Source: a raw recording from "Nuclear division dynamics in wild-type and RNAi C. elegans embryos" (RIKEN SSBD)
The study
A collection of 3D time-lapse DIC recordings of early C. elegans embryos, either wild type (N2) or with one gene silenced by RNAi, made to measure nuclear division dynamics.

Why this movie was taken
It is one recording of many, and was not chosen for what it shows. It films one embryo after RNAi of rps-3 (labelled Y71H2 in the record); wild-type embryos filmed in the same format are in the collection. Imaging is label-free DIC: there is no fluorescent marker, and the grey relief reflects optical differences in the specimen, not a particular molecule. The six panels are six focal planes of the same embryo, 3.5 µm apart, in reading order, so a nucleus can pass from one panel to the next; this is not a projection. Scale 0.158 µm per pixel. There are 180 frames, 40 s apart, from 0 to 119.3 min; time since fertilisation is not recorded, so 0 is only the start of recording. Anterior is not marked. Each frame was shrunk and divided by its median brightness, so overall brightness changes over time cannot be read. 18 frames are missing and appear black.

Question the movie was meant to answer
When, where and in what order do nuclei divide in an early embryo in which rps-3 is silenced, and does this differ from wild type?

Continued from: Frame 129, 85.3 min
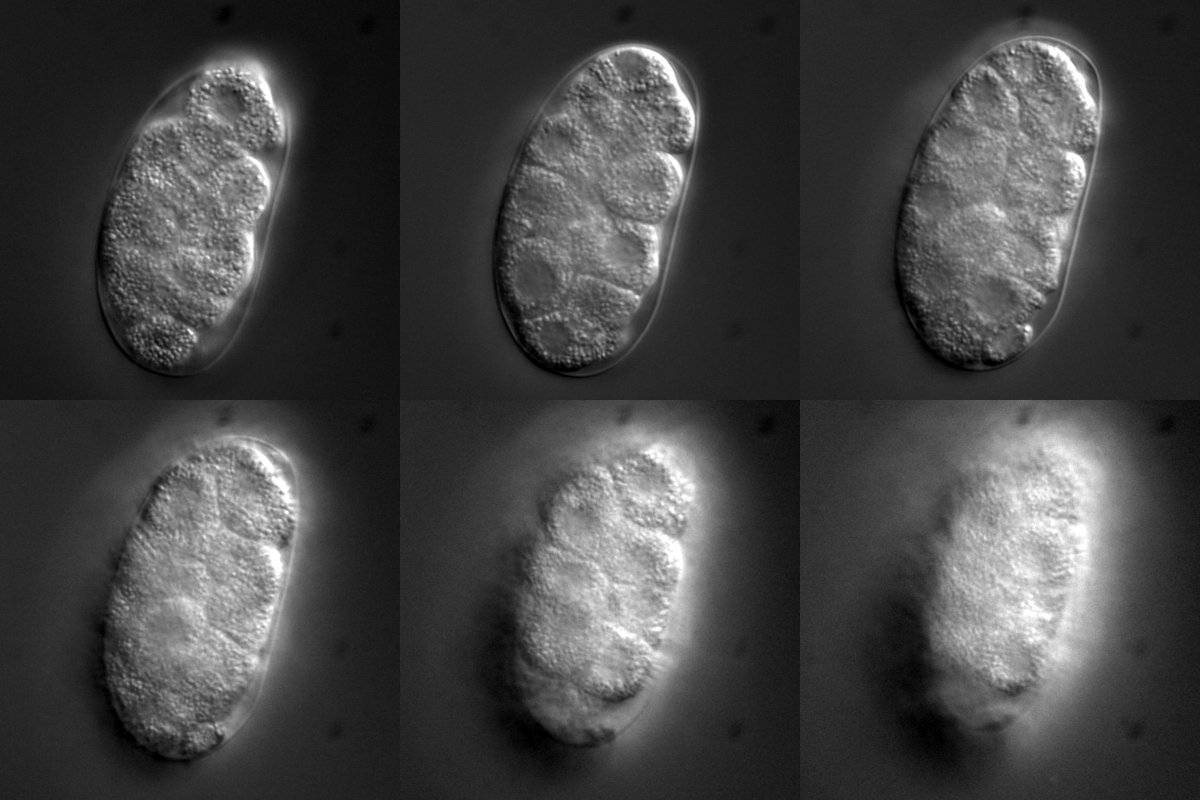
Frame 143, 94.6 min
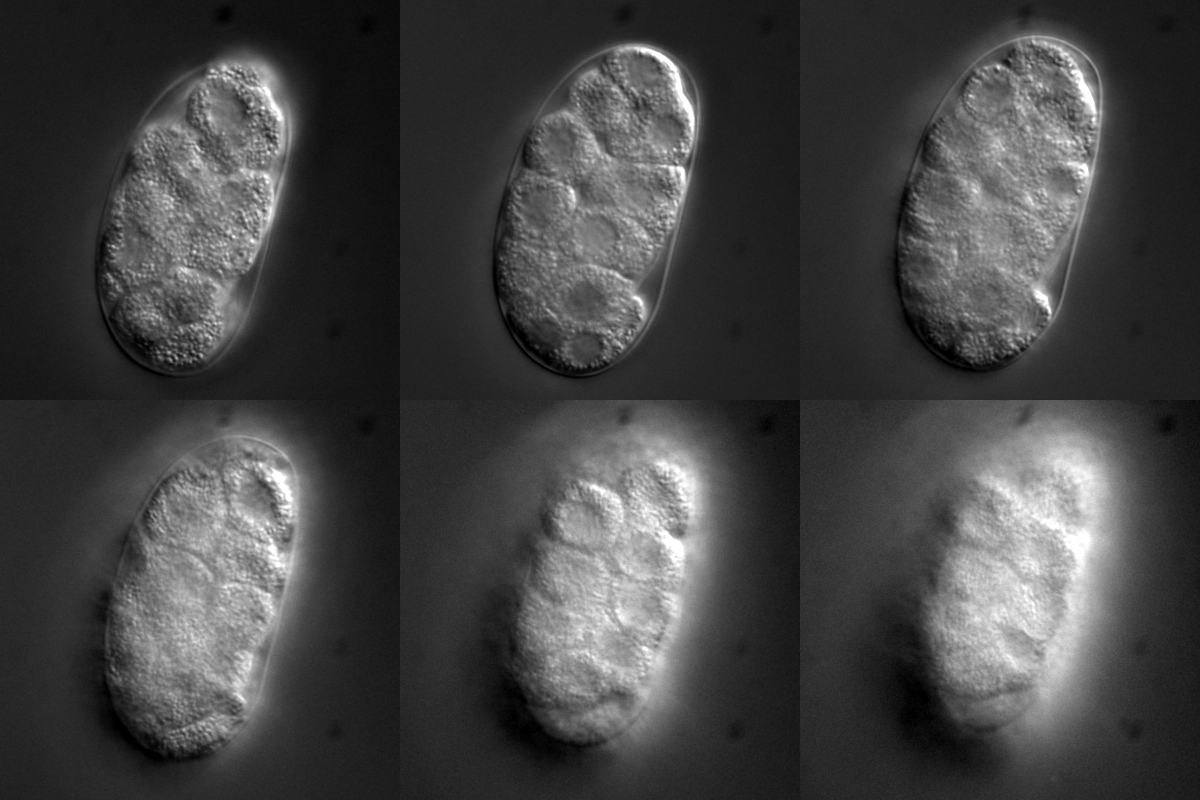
The endodermal precursors begin moving inward while the AB lineage stays in interphase. Ea's nucleus, sharp since E divided, sinks from about 9.5 µm beneath the surface at 87.3 min to about 14 µm at 94.0 min, toward the embryo's centre, and a gap opens between the ventral posterior surface and the shell. If every sister cell has divided, the embryo has about 26–28 cells. In wild type, Ea and Ep internalise from the ventral side from the 26-cell stage [PMC3583717], using apical myosin, so this is probably the start of gastrulation; the myosin itself is not visible here.

The mid-embryo cells that had rounded up are replaced by smaller cells with new boundaries by 90.0 min, and round nuclei lie on both sides by 91.3 min, so the suspected MS-daughter cleavages are likely. The anterior AB nuclei have persisted since about 75 min and swell through 94.6 min, the nearest from about 5 to 8 µm, consistent with nuclear import and S-phase chromatin decondensation.

The large dorsal posterior nucleus loses its outline between 88.0 and 90.0 min, and new nuclei appear nearby by 93–94.6 min. A C daughter may have divided, about 21–23 min after C, but moving cells could also explain it. A small nucleus persists at the posterior pole, probably in a P3 daughter, beside a larger one that is probably Ep's. No rps-3 delay is obvious.

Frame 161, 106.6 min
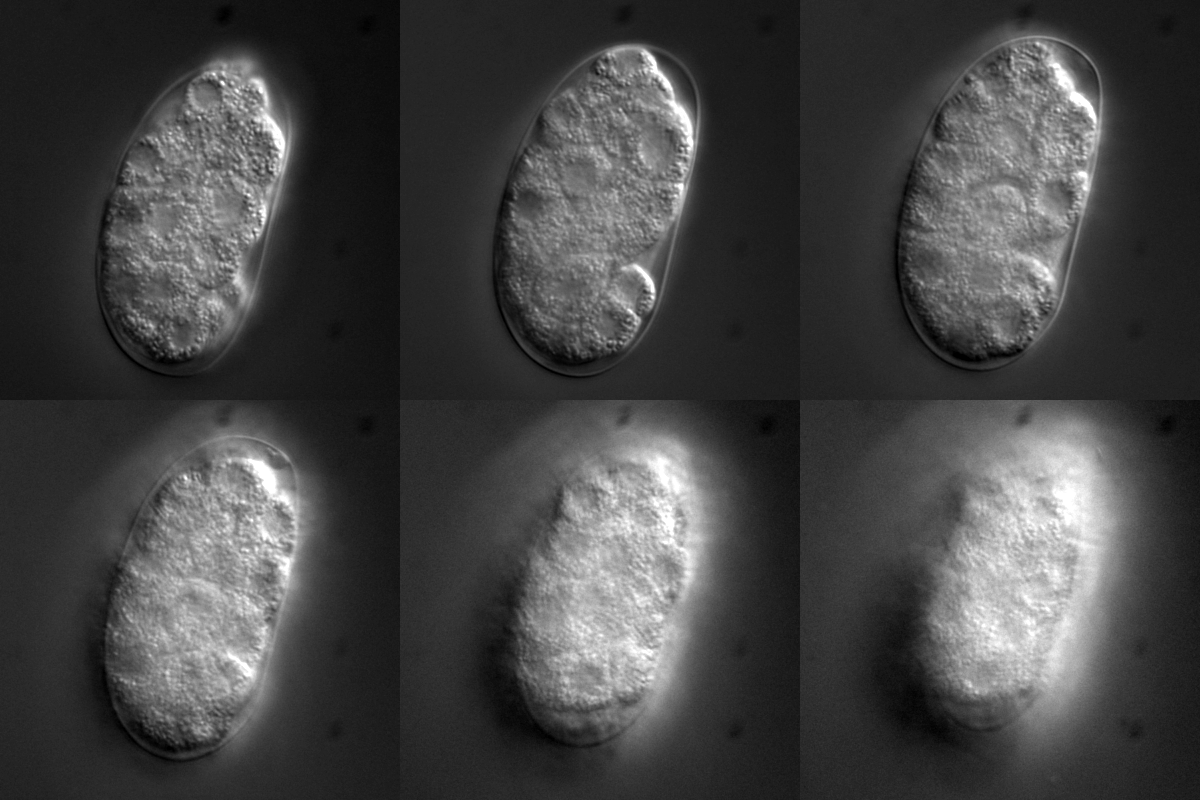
The AB lineage goes through another mitotic round, and the endodermal precursors, now deep, end their long interphase. The large anterior nuclei are still present at 96.6 min, but clefts cut the cap from 97.3 min, and by 98.6 min it is scalloped and a small nucleus-bearing cell sits at the anterior tip, where its nucleus persists. The cap also draws back from part of the shell, probably through mitotic rounding and repacking. This comes about 24 min after the cap cleaved at 73 min, fitting the gradual lengthening of wild-type AB cycles.

The central nucleus, probably Ea's, reaches about 15 µm beneath the surface, stays sharp to 104.6 min and is lost by 105.3 min. Because it vanishes between neighbouring time points in both of its planes, envelope breakdown is more likely than further sinking. The larger posterior nucleus, probably Ep's, grows dim in its first plane from about 99 min but stays clear one plane deeper until about 105–107 min. Both thus hold intact nuclei for about 40 min, against 16–24 min in AB; in wild type these E daughters acquire an extended cycle with a G2 phase [PMC9641140].

The small polar nucleus, P4 or D, remains intact and shifts sideways. A lobe rounds out beside it from about 104 min; it may be a new daughter or a bulging cell. Mitosis continues without an evident rps-3 arrest, but subtle slowing cannot be excluded.

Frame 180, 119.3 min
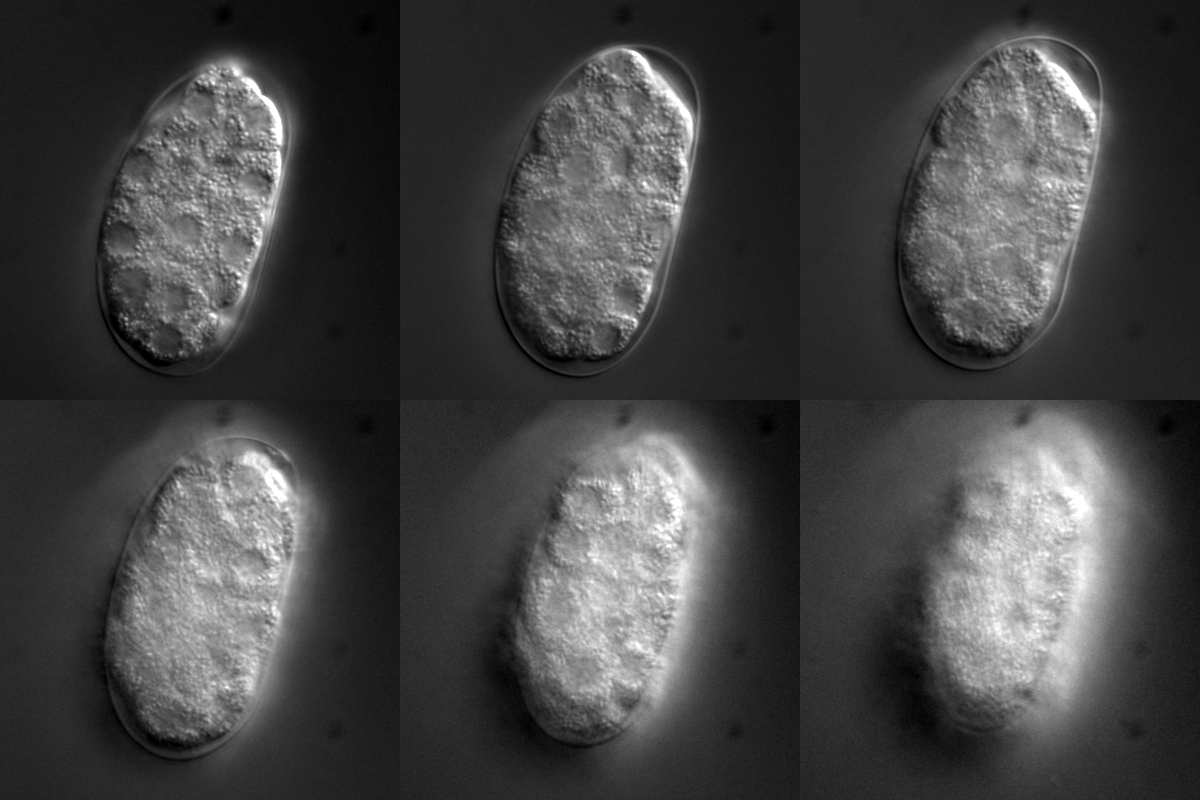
The embryo's surface cells have passed through another burst of divisions and returned to interphase. By 108.6 min several flank cells round into separate lobes; paired nuclei stand in some of them by 111–113 min, and by 115.3 min the lobes have flattened and the near surface of the mid and posterior embryo carries more small round nuclei. They stay sharp through 119.3 min at roughly 5 µm across or less, consistent with completed cytokinesis and envelope reassembly, although missing frames at 110.0–110.6 min hide part of mitosis. Their smaller size fits successive cleavages without growth.

The posterior lobe also flattens, and by 119.3 min small nucleus-bearing cells lie beside a notch at the pole. It was thus probably a mitotic or newborn cell, but P4, D and C descendants can no longer be told apart. No sharp disc returns where the two E daughters lost their nuclei; they have probably divided inside the embryo, but the deep planes are too hazy to show four endodermal nuclei.

Nuclear division therefore continues to the end without visible arrest. Maternal ribosomes probably sustain it, but weak knockdown is equally possible, and subtle timing defects in these late rounds would need a full lineage comparison with wild type.

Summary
The zygote polarises its cortex, unites its pronuclei and divides unequally, so its daughters inherit different cell-cycle speeds. Pseudocleavage is visible from 0.0 min; the pronuclei meet by 7.3 min and their envelopes break down at 10.0–10.7 min. A larger AB and smaller P1 separate at 14–16 min. AB cleaves at about 27.3 min and P1 about two minutes later, and the confining eggshell helps pack their daughters into a rhomboid four-cell embryo. ABa and ABp divide near 40.7 min, EMS furrows by 44.7 min, and P2 buds off a small posterior cell, probably P3, by 48–49.3 min. AB-lineage rounds follow near 54–58, 71–74 and 97–99 min, with further surface divisions near 108–113 min. Between them the slower lineages divide: probably MS and E at 62–64 min, C at about 67 min, P3 at 73–75 min, the MS daughters at 83–85 min and a C daughter near 90 min. The two E daughters keep intact nuclei for about 40 min, and Ea moves inward from about 87 min, as in the first step of gastrulation. Cells alternately round up in mitosis and flatten in interphase, becoming smaller without evident growth. Maternal ribosomes and proteins probably sustain these cycles, but DIC does not show this.

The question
The movie answers this partly. Early order is clear: zygote (10.7–16), AB before P1 (27.3–29.3), ABa and ABp nearly together (38–40.7), then EMS (41.3–44.7) and P2 (46.0–48). Positions are also readable: unequal first cleavage, transverse AB division, and longitudinal P1 and EMS divisions. Later identities (MS, E, C, P3) are probable, and their order matches wild type. Timing is close too: from pronuclear to AB envelope loss takes about 15 min here and 13–14 min in three wild-type recordings of the collection, and from AB to ABa/ABp envelope loss about 13 min against 14 min. A second rps-3 RNAi embryo, however, takes about 21 min for the first interval, so slowing may vary between embryos. Temperature and knockdown are unrecorded, so this embryo cannot show that rps-3 is dispensable.

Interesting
1. *Nuclei become smaller as cells divide.* AB-daughter nuclei reach about 8 µm at 36.0 min, whereas many surface nuclei are about 5 µm or less at 119.3 min. Nuclear size may scale with cell volume or limited import factors. The trend is fairly certain, its cause is not. Measuring maximum nuclear and cell volumes with histone and membrane markers, with import altered, would test it.

2. *An anterior AB descendant protrudes into the shell gap at 44.7 min, then flattens.* Mitotic cortical tension, weak adhesion or embryo rolling could explain it. The protrusion is clear, its mechanism a guess. Imaging myosin and E-cadherin in several rps-3 and wild-type embryos would show whether it is unusual.

3. *A ventral nucleus, probably Ea's, sinks from about 8 to 15 µm beneath the surface between 78 and 101 min and breaks down only at about 105 min.* In wild type, Ea and Ep internalise from the 26-cell stage [PMC3583717] and have lengthened cycles with a G2 phase [PMC9641140]. Both features seem to survive rps-3 RNAi. The movement is fairly certain; the lineage name is probable. A histone marker with an endodermal reporter and tagged myosin would confirm it.

